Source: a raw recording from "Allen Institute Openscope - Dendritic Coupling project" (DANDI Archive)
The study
Awake head-fixed mice, free to run on a wheel, were habituated to Gabor-patch sequences and natural movies whose patterns were violated in later sessions. The project tests predictive coding ideas about coupling between apical dendrites and somata.

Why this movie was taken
It is one of many sessions, an excerpt not chosen for what it shows; here some movies are played reversed. Male mouse 631188 (Rbp4-Cre;Camk2a-tTA;Ai93, 149 days), visual area PM. Layer 5 pyramidal neurons express GCaMP6f (brighter when calcium rises with activity). Two-photon, two simultaneous planes: left, nominal 20 µm, aimed at apical dendrites; right, nominal 300 µm, aimed at cell bodies. Bright cells can ghost at the same spot in the other panel. Clip 0 to 44.41 s, 160 frames; 10.7 Hz raw, 3 averaged per frame (about 0.28 s). Motion-corrected and denoised by the authors; contrast fixed separately per panel, gamma 0.7; scale not recorded. Stimuli, with 1 s blanks between: 'flower' forward then reversed 0.8-9.8 s; 'flower' reversed 10.8-19.8; 'Touch of Evil' reversed then forward 20.8-29.8; 'Touch of Evil' forward then reversed 30.8-39.8; 'worms' reversed from 40.8. Switch times within movies are not given. Running averages 0-2 cm/s.

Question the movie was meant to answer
Does activity in apical dendrites and somata, and their coupling, depend on how well visual input matches predictions?

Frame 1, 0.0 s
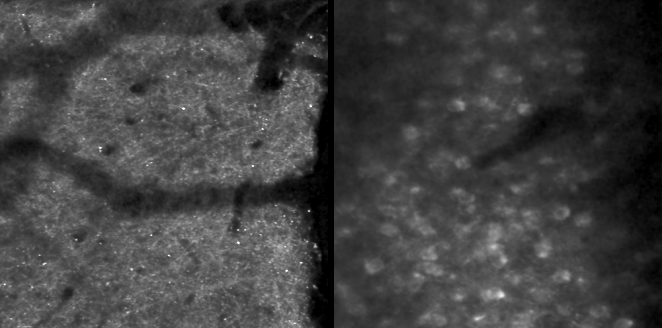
These layer 5 pyramidal neurons span the depth of visual area PM, so the two planes sample opposite ends of one cell type. Near the pia, their apical tufts form a dense felt of fine GCaMP6f-filled branches with bright puncta, probably small dendritic segments or branches seen end-on. Pial vessels and smaller penetrating ones interrupt it as dark gaps, because blood carries no indicator. In the deeper plane the somata appear, several as rings because GCaMP6f is largely kept out of the nucleus; a larger vessel crosses among them.

In other work, basal and perisomatic dendrites receive much of the feedforward drive, while layer 1 tufts receive feedback from higher areas and thalamus. Strong tuft input can trigger dendritic calcium spikes that promote burst firing, and somatic spikes can propagate back into the tuft. The experiment asks whether reversing familiar movies changes either compartment or their coupling.

The first movie has not begun, and the mouse is nearly still. A few somata are brighter than their neighbours and the tuft is uniformly textured, but one frame cannot separate ongoing activity from uneven expression or depth. Nor can any branch be matched to its own soma here, so this frame serves as the baseline.

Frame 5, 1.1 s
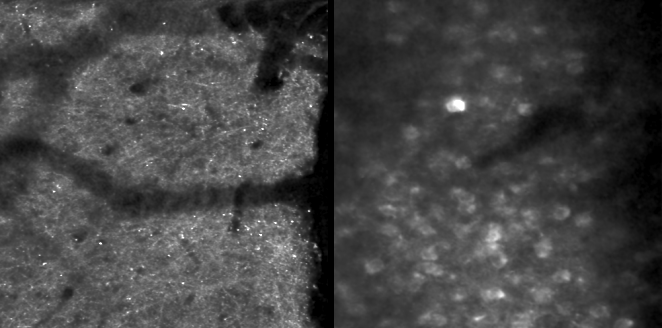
A few layer 5 neurons burst into activity just as the first "flower" movie begins, while most of their neighbours stay near baseline. Somata hold steady until 0.6 s; at 0.8 s one beyond the tip of the deep vessel and one in the denser cluster brighten together. The first climbs further by 1.1 s, whereas the second has peaked and slipped slightly. A GCaMP6f rise continuing over successive frames probably means several spikes, each admitting calcium through voltage-gated channels, rather than a single one.

The tuft changes in the same interval: puncta and short branch segments light up beside the pial vessel at 0.8 s, then others appear more widely by 1.1 s. These could be back-propagating spikes or local synaptic input; at about 0.28 s per frame, their order cannot be resolved, nor can they be matched to the active somata. The timing fits a visual onset response, but spontaneous firing remains possible after one presentation. The steady glow of most other somata before onset probably reflects expression and depth.

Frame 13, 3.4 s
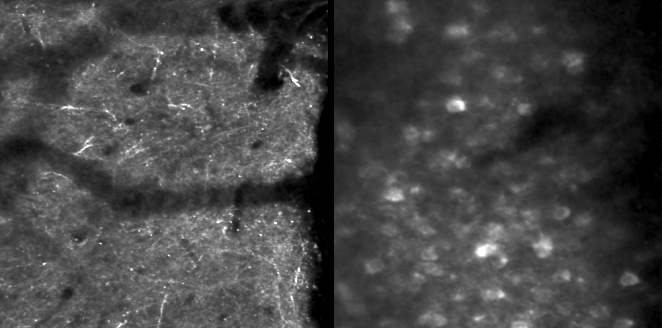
The layer 5 population moves from brief, scattered activity to a broad co-activation midway through the first "flower" movie. Different somata take short turns: one in the cluster and another deeper in it are bright at 1.4 s, then a third at the cluster's edge at 2.0 s, which has mostly faded by 2.5 s as calcium is extruded and GCaMP6f releases it. The cell beyond the vessel tip fades from 1.4 to 3.1 s, then rises again. At 3.4 s it is joined by many somata, including several that had been barely visible.

The tuft changes alongside. A few branches appear at 2.0 to 2.2 s and near the tissue edge at 3.1 s, then long stretches of many branches light up at 3.4 s. Calcium along whole segments suggests back-propagating spikes or dendritic calcium spikes more than isolated synaptic inputs. Soma-tuft coupling is plausible, but no pair is matched. A shared visual feature or a spontaneous network event could explain the synchrony; repeats would help distinguish them.

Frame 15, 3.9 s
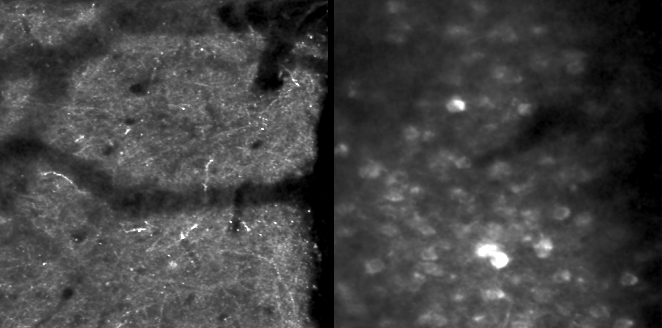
The broad layer 5 co-activation breaks up within half a second, leaving a few strongly active neurons. Somata along the tissue margins and in the middle of the field dim by 3.9 s, probably because spiking stops and calcium is cleared. In the dense cluster, a soma that was a dim ring at 3.4 s surges by 3.6 s and stays bright beside its still-active neighbour, suggesting a spike burst. Its nucleus now looks filled, most likely because display saturation and out-of-focus light hide the ring. The cell beyond the vessel tip also stays bright.

The tuft turns over rather than simply fading. Most segments lit at 3.4 s persist at 3.6 s and are largely gone by 3.9 s, while others beside and below the pial vessel strengthen from 3.6 s. This handover probably reflects different neurons, or different branches of the same ones, becoming active in turn. The newer branches overlap in time with the cluster cell's surge, but cannot be assigned to it.

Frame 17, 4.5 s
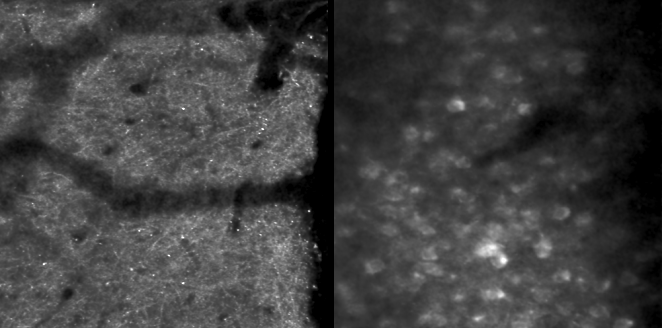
Layer 5 activity winds down across both compartments, although the first "flower" movie is still playing, so the drop does not mark the end of visual input. The two bright cluster somata and the cell beyond the vessel tip dim stepwise through 4.2 to 4.5 s without rebounding, and no comparable new burst replaces them. This gradual fall probably means that spiking has slowed or stopped while pumps and exchangers remove calcium and GCaMP6f releases it. The cluster cell that surged last shows a dim centre again beside one bright side, supporting the earlier reading that display saturation had hidden its nucleus.

The tuft segments around the pial vessel weaken by 4.2 s and nearly merge with the felt by 4.5 s, while the brightest somata still glow. Thin branches, with more membrane per volume, generally clear calcium faster, but separate display scaling prevents a direct comparison. The shared decline fits soma-tuft coupling without proving it.

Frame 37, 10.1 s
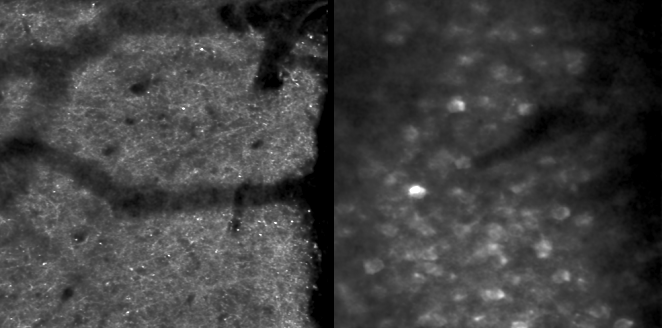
Layer 5 activity becomes sparse after the earlier co-activation, with a few neurons firing strongly in turn against a mostly steady population. At 5.0 to 5.3 s a previously dim soma right at the deep vessel's tip surges, and several separate lengths of tuft branch light up with it. The branches are dark by 5.9 s and the soma near baseline by 6.4 s. No other soma rises comparably, so a spike burst with back-propagation or a dendritic calcium spike is plausible, but one or more neurons with somata outside the field could own those branches.

A soma across the vessel peaks modestly at 7.0 s, and a cluster cell more strongly at 7.8 s, with two tuft segments rising from 7.5 s and peaking with it. At 8.9 to 9.2 s the cell beyond the vessel tip flares again. A short tuft segment above the pial vessel brightens with it, as it did during this cell's flares at 1.1 and 3.4 s, so this repeated match is a stronger pairing than the single one at 5.3 s. An edge soma joins at 9.2 s.

Another soma is already bright at 9.8 s, as the movie ends, and intense at 10.1 s with little tuft change. Its rise falls too close to the switch to separate an offset response from earlier or spontaneous firing. Its tuft may lie outside the field, or its spikes may not invade it.

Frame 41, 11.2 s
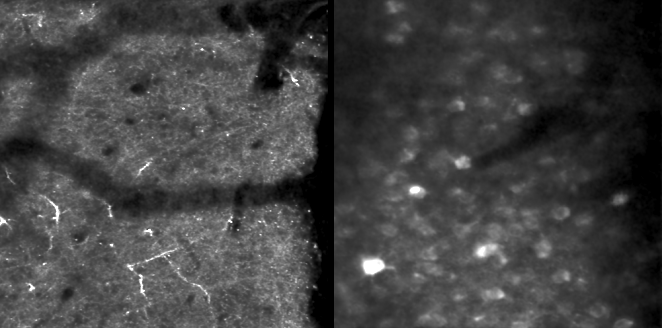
Layer 5 neurons restart activity across the blank and into the reversed "flower" movie, ending in a strong tuft event. The intensely bright soma dims at 10.3 s, then recovers by 10.9 s, suggesting a second round of spiking. The vessel-tip soma surges at 10.6 s, before the movie begins, so that onset cannot evoke it. A tuft branch beside the penetrating vessel lights up with it, but the pairing is weak: that branch had also fired at 3.4 s without this soma, and the branches lit with the soma at 5.3 s now stay silent.

After movie onset, a soma set apart from the cluster brightens slightly at 10.9 s and becomes intense at 11.2 s, calcium revealing a process leaving it; a cluster soma surges too. Tuft branches follow the same course: faint at 10.9 s, then long, branching stretches at 11.2 s. Their thread-like form is not that of ghosted somata. Strong calcium along whole branches favours bursts with back-propagation or dendritic calcium spikes, and the soma set apart from the cluster is the likeliest owner, although which compartment led is unresolved. The timing fits an onset response, though spontaneous firing remains possible, and nothing yet isolates an effect of reversal.

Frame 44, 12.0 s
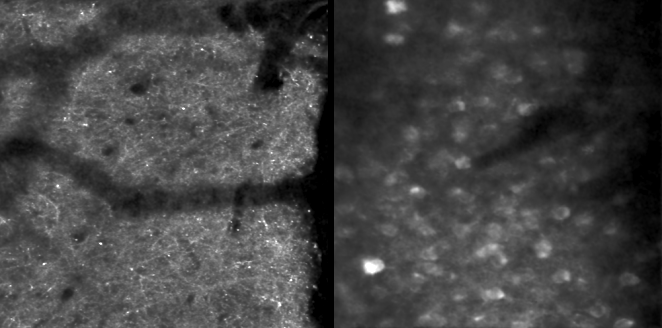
The layer 5 tuft event collapses while its most active soma stays loaded with calcium, and activity passes to other neurons. The long branching segments hold through 11.5 s, are faint by 11.7 s and merge into the felt by 12.0 s. The soma set apart from the cluster stays saturated until 11.7 s and only begins to dim at 12.0 s, although its visible process is already fading. Thin processes probably clear calcium faster, with more membrane per volume, but saturation hides the soma's early decay and continued somatic spiking without tuft invasion is possible. The cluster soma and the vessel-tip soma fade sooner.

A soma at the tissue edge surges at 11.5 s. A separate branch above the pial vessel appears then, peaks at 11.7 s and is gone by 12.0 s, a loose temporal match rather than a pairing. At 12.0 s several dim somata and scattered tuft puncta rise modestly together, perhaps broader weak recruitment by the movie or a spontaneous network fluctuation.

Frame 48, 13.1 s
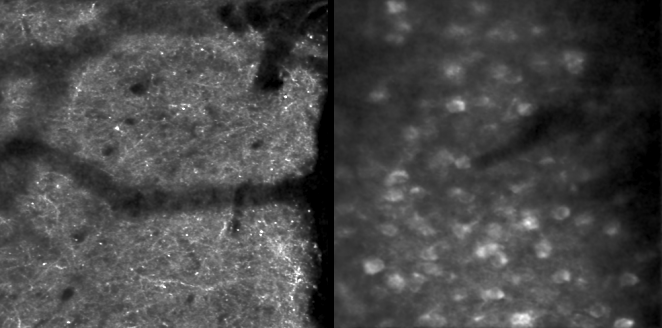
Layer 5 activity passes rapidly between neurons, then broadens about 2.3 s into the reversed "flower" movie. The soma set apart from the cluster falls steadily from 12.0 s and is a dim ring by 13.1 s, as expected if spiking has stopped and calcium is being cleared. At 12.3 s a soma at the field's corner surges while separate stretches of tuft branch flare near the tissue edge. The branches have mostly faded by 12.6 s, but the soma stays bright through 12.8 s, making another possible but unproven pairing.

A mid-field neuron with calcium visible in its emerging process peaks around 12.3 to 12.6 s, and a crescent-shaped soma takes its turn at 12.8 s. By 13.1 s many somata are active together, at least as many as at 3.4 s, while the tuft response is smaller: a long branch and a group near the edge light up, including some of the edge branches that fired at 3.4 s. The similar delay after onset could reflect visual drive, but the opposite playback order makes shared content uncertain, and spontaneous network activity remains possible.

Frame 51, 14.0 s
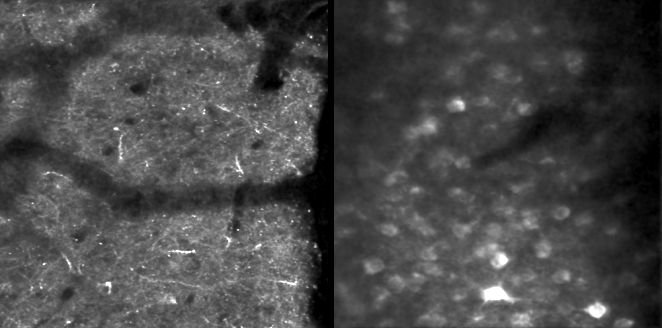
The layer 5 population stays broadly active while a few neurons fire intensely, loosely echoing the sequence after 3.4 s. The tuft group near the tissue edge fades by 13.4 s as the cell beyond the vessel tip flares again; the short tuft segment that accompanied its flares at 1.1, 3.4 and 8.9 s brightens with it, which strengthens that pairing. At 13.7 s a cluster soma surges with its ring still visible. It is the cell that surged at 3.6 s, and a tuft branch just below the pial vessel that lit then lights again now, so this soma probably owns it.

A neuron below it climbs to saturation at 14.0 s, its calcium-filled cell body tapering into processes, while a soma near the field's corner also surges. The continuing rises probably reflect spike bursts. Other separate tuft segments on both sides of the pial vessel appear at 13.7 s and strengthen at 14.0 s. A thin optical plane can cut one branching tuft into such scattered pieces, so one or several neurons could own them, and neither owner nor leading compartment is clear. One diffuse patch near the saturated soma's corresponding position may be a ghost.

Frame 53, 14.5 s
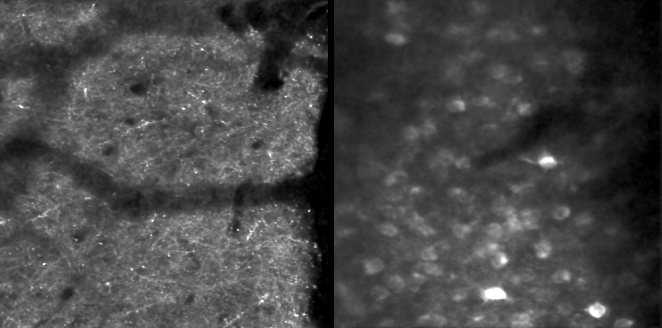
Layer 5 activity is handed to another neuron, and a different set of tuft branches becomes active with it. A soma beside the deep vessel rises slightly at 14.2 s, then surges at 14.5 s and fills a slender process with calcium, probably reflecting several spikes. A soma far from the cluster also brightens then.

The segments lit at 14.0 s weaken by 14.2 s and are nearly gone at 14.5 s, when other branches appear on both sides of the pial vessel. The vessel-side neuron or several others could own them.

The cluster soma fades quickly to a ring with one bright side, whereas the neuron below it remains saturated as its processes dim, again consistent with faster clearance in thin processes. The suspected ghost patch also fades; because saturation can hide the soma's decay, this neither confirms nor excludes a ghost. The sequence fits sparse, successive recruitment, but not specifically a response to reversal.

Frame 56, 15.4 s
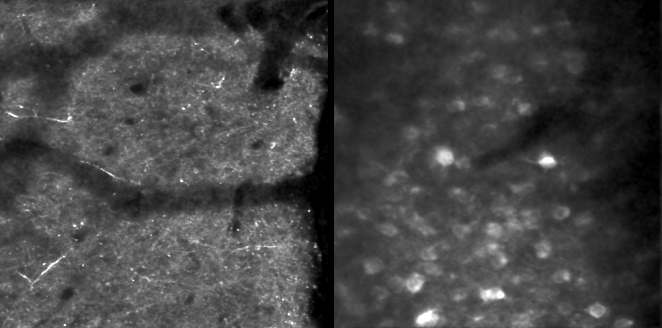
Layer 5 neurons fire in overlapping waves, with tuft branches following two separable time courses. A cluster soma surges at 14.8 s and fades to a dim cell by 15.4 s, whereas a ring-shaped soma outside the cluster and one at the tissue edge start at 14.8 s, peak at 15.1 s and then ease. A long tuft branch below the pial vessel matches the latter pair: faint at 14.8 s, strongest at 15.1 s and fading by 15.4 s.

A second set, along the pial vessel and near the tissue edge, is faint at 15.1 s and strong at 15.4 s, as a soma just beyond the deep vessel's tip surges. These shared courses fit spike bursts with back-propagation or dendritic calcium spikes, but two somata could explain the first set, and out-of-field neurons either. A V-shaped branch bright at both times fits neither course cleanly.

The vessel-side neuron stays strongly loaded, with its process still visible, suggesting continued spiking or slow clearance.

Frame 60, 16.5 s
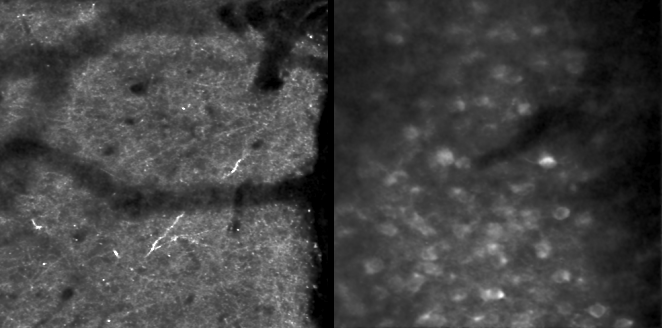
Layer 5 somata wind down together, then a set of tuft branches fires without any clear somatic partner. The ring-shaped soma outside the cluster drops sharply by 15.6 s as the V-shaped branch almost vanishes, while the tissue-edge soma fades more gradually. The soma beyond the vessel tip holds through 15.6 s and then declines; the branches that rose with it hold equally, weaken by 15.9 s and are nearly gone by 16.2 s. That shared course strengthens the pairing, with the branches again clearing sooner. The vessel-side soma visibly dims only at 16.5 s, so saturation probably hid its earlier decay.

At 16.2 s the tuft is quiet, yet by 16.5 s branched segments flare on both sides of the pial vessel while no soma in the plane rises comparably. They are not new: they match, in place and strength, about half of the branches lit at 5.3 s with the vessel-tip soma, which now stays flat. A recurring set like this probably belongs to one neuron. Its soma is then more likely outside the imaged plane than at the vessel tip; otherwise the vessel-tip cell is showing a dendritic spike with little somatic firing. A delayed somatic rise is not yet excluded.

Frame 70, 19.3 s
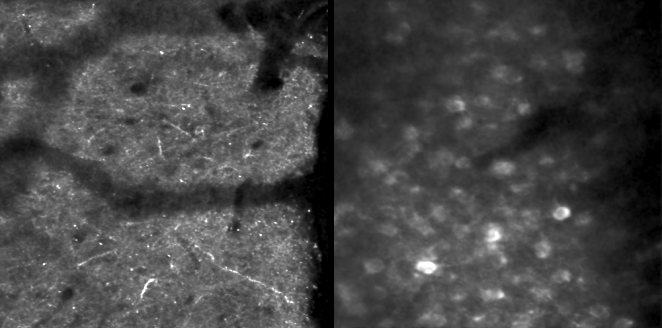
Layer 5 activity falls into a lull of more than a second, then returns first in one neuron and then across the population, all within the same reversed "flower" movie. The branches that flared at 16.5 s are gone by 17.0 s and no soma has risen after them, which makes a delayed somatic response unlikely; an owner outside the plane or a local dendritic event remains possible. The vessel-side soma fades gradually through 17.9 s.

By 18.4 s the ring-shaped soma outside the cluster jumps from a faint ring to saturation, calcium filling a short process, probably a strong spike burst. Tuft segments near the tissue edge light up with it, then weaken at 18.7 s while the soma stays saturated, another plausible pairing. By 19.3 s its ring is back.

At 19.3 s, before the movie ends, two cluster somata, one alongside the deep vessel near its tip and several others rise as many separate branches light up. The vessel-tip cell that fired at 5.3 and 10.6 s is not among them. This could be shared visual drive or a spontaneous network event.

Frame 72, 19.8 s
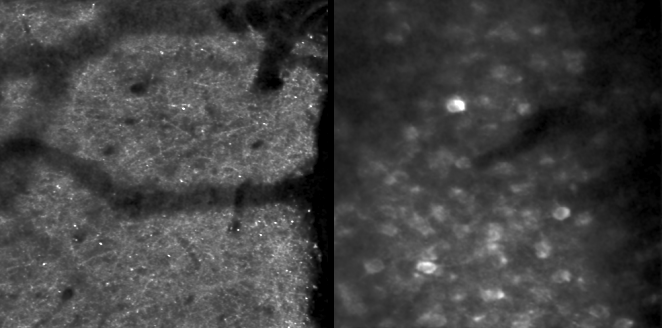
The broad layer 5 co-activation ends within half a second, and the decline starts before the reversed "flower" movie stops, so stimulus offset cannot have triggered it. The long tuft branch toward the tissue edge and the short bright one below the pial vessel have lost about a third of their signal by 19.6 s and merge into the felt by 19.8 s. The soma alongside the deep vessel and one cluster soma fade with them, while the brightest cluster soma stays saturated through 19.6 s and shows its ring only at 19.8 s. As before, thin branches probably clear calcium sooner than cell bodies, although saturation hides when that soma began to decay.

One neuron runs against the trend. The cell beyond the vessel tip, only modestly bright at 19.3 s, surges at 19.6 s and remains intense, probably through a spike burst. The short tuft segment above the pial vessel brightens with it at 19.6 s, then weakens. This segment also lit during the same cell's flares at 1.1, 3.4, 8.9 and 13.4 s, and it lies away from the soma's corresponding position, so a ghost is unlikely. The repetition makes this one of the better supported pairings, although no dendrite has been traced between the planes.

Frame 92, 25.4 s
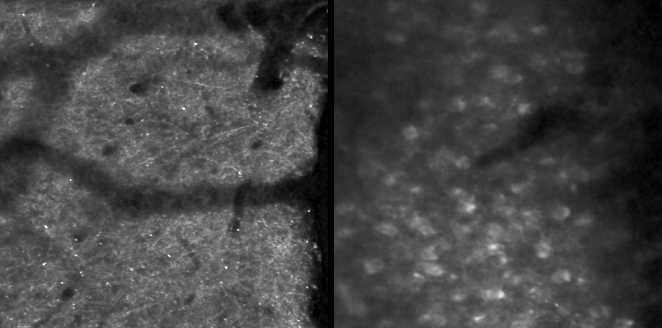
Layer 5 activity subsides into a quiet stretch spanning the blank and the start of reversed "Touch of Evil", then resumes sparsely. The cluster soma has lost its calcium load by 20.7 s, while the cell beyond the vessel tip is still dimming then and is near baseline by 21.8 s. Almost no soma or branch rises from 21.2 to 22.9 s, so the new movie evokes no clear onset response. A diffuse brightening of both planes from about 22.9 s also appears inside the vessels, so it cannot be read as firing alone.

From 23.2 to 23.5 s a different soma, to one side of the vessel tip, surges, probably with a spike burst, as separate tuft segments flare above the pial vessel. The segments are nearly gone at 23.7 s and the soma by 24.6 s. With no comparable somatic rival, this is a plausible pairing, but an out-of-plane owner remains possible.

Weaker events follow. A cluster soma peaks at 23.7 s and is already fading when tuft segments at the tissue edge peak at 24.6 s with no soma rising, so those segments probably belong to a cell outside the plane. Another soma brightens at 25.1 to 25.4 s with faint branches above the pial vessel. The lull could reflect less effective visual drive or a change in brain state, not specifically reversal.

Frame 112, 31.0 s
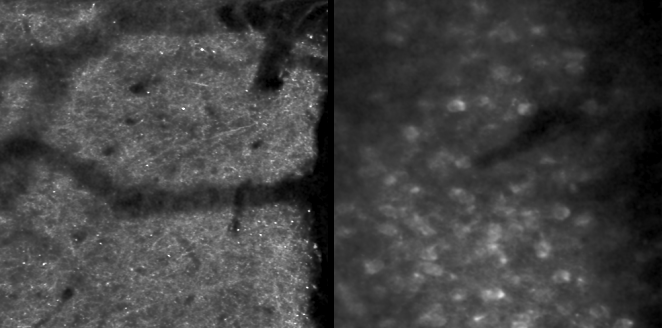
Layer 5 activity stays mostly sparse through the rest of "Touch of Evil", then recruits several somata just before the movie ends. At 25.7 to 26.0 s a cluster soma saturates and long tuft branches light up on both sides of the pial vessel; they fade by 26.3 s while the soma is still bright, a plausible pairing with the soma again slower to clear. At 26.3 s the soma that fired at 23.5 s rises once more, and one of its tuft segments returns with it, which strengthens that pairing.

At 27.9 to 28.2 s one long tuft branch fires strongly along a continuous stretch, while the only soma to follow its course is a faint one across the deep vessel. That cell may own the branch, with little somatic firing; an out-of-plane owner is the alternative.

From 29.3 to 29.9 s at least six somata rise in succession, including the cell beyond the vessel tip, with few tuft branches. The first begin before the 29.8 s offset, so offset cannot have started this. During the blank, at 30.2 to 30.4 s, separate tuft segments light up while those somata are already fading, probably from other cells. By 31.0 s both planes are quiet, with no onset response yet.

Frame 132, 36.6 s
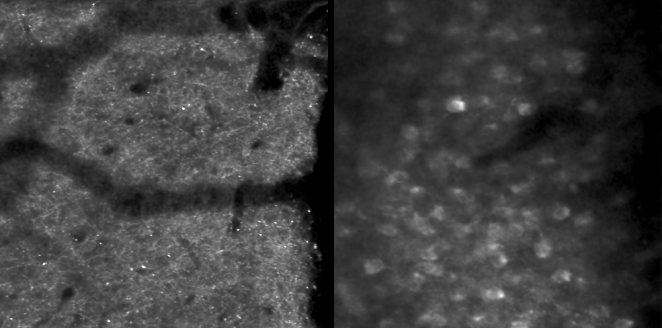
Layer 5 neurons fire sparsely, in brief successive bursts, during "Touch of Evil", and several earlier soma-tuft matches recur. The cell beyond the vessel tip flares at 31.3 s, half a second after onset, without its usual tuft segment. At 33.0 s a soma across the deep vessel surges as a long tuft branch lights up; it is the same branch and soma as at 28.2 s. The branch was about as bright then, although the soma rose less than half as much, so the two compartments need not scale together. By 33.5 s the branch has lost most of its signal while the soma keeps about two thirds, and neither is saturated.

At 33.8 s the soma set apart from the cluster fires again, and the curved and branching tuft segments that lit with it at 11.2 s return. Both stay silent between those events, making this the most distinctive soma-tuft pairing. A second soma is bright with it and another beside the vessel rises modestly. At 34.6 to 34.9 s the cluster cell of 3.6 and 13.7 s surges with its branch below the pial vessel, again, beside a bright soma at the field's edge.

After a quiet spell, the cell beyond the vessel tip surges at 36.0 s with its short tuft segment and is fading by 36.6 s. Its weaker flare at 31.3 s may have held too few spikes to invade the tuft.

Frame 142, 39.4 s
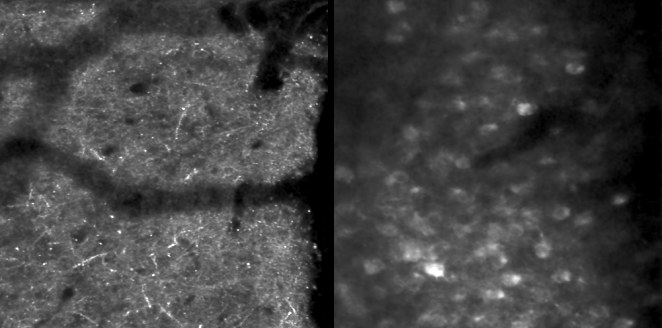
Layer 5 neurons pass activity on in quick succession late in "Touch of Evil", ending in a broader recruitment before the movie stops. The cell beyond the vessel tip fades by 37.1 s as a corner soma lights up with a few separate tuft segments, which rise slightly ahead of it from 36.6 s. The same corner soma and segments were weakly active together at 6.7 to 7.0 s, a second coincidence that supports the pairing. At 37.4 s that soma is already dimming, yet other branches flare on both sides of the pial vessel. Only an edge soma rises with them, modestly, and it has fired before without these branches, so owners outside the plane or local dendritic spikes are likelier.

The reverse follows at 38.0 s: somata beside the deep vessel, in the cluster and at the field's edge are bright while the tuft is mostly quiet. Their branches may be out of plane or already cleared, so this does not establish that tufts led.

Long branches appear faintly at 38.5 s and strengthen by 38.8 s as a second vessel-side soma peaks, a plausible pairing. By 39.4 s they give way to another scattered set that peaks together with a saturating cluster soma, while several others rise, before any offset response is possible.

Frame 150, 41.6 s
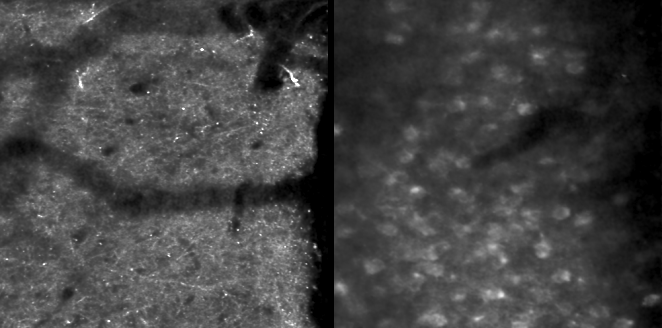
Layer 5 neurons go from a broad ensemble to one strongly active soma during the blank, then to tuft activity with little somatic match as reversed "worms" begins. The saturated cluster soma dims at 39.7 s as its neighbour peaks, and a soma above the cluster starts rising and is saturated by 39.9 s. It is the cell that was intensely bright at 9.8 to 10.1 s, so it has now fired at two of four movie endings; it also fired in mid-movie at 33.8 s. An offset response is possible, but its rise begins within a frame of the switch, so earlier firing is not excluded. The tuft is quiet by 40.2 s, again showing somatic activity without visible branch calcium.

At 40.8 s another soma, already up at 40.5 s, peaks as a long thin branch and scattered segments light up. An edge soma then surges at 41.1 s with two short tuft segments that rise from 40.8 s and fade by 41.6 s, another tentative pairing.

From 41.3 s thick, intense segments flare beside the large surface vessels and hold through 41.6 s. The one beside the penetrating vessel is the branch that lit with the vessel-tip soma at 10.6 s, but that soma now stays flat, so it is probably not the owner. A soma across the deep vessel rises modestly. Owners outside the plane or dendritic calcium spikes are likely. The timing fits an onset response, but one presentation cannot exclude spontaneous activity.

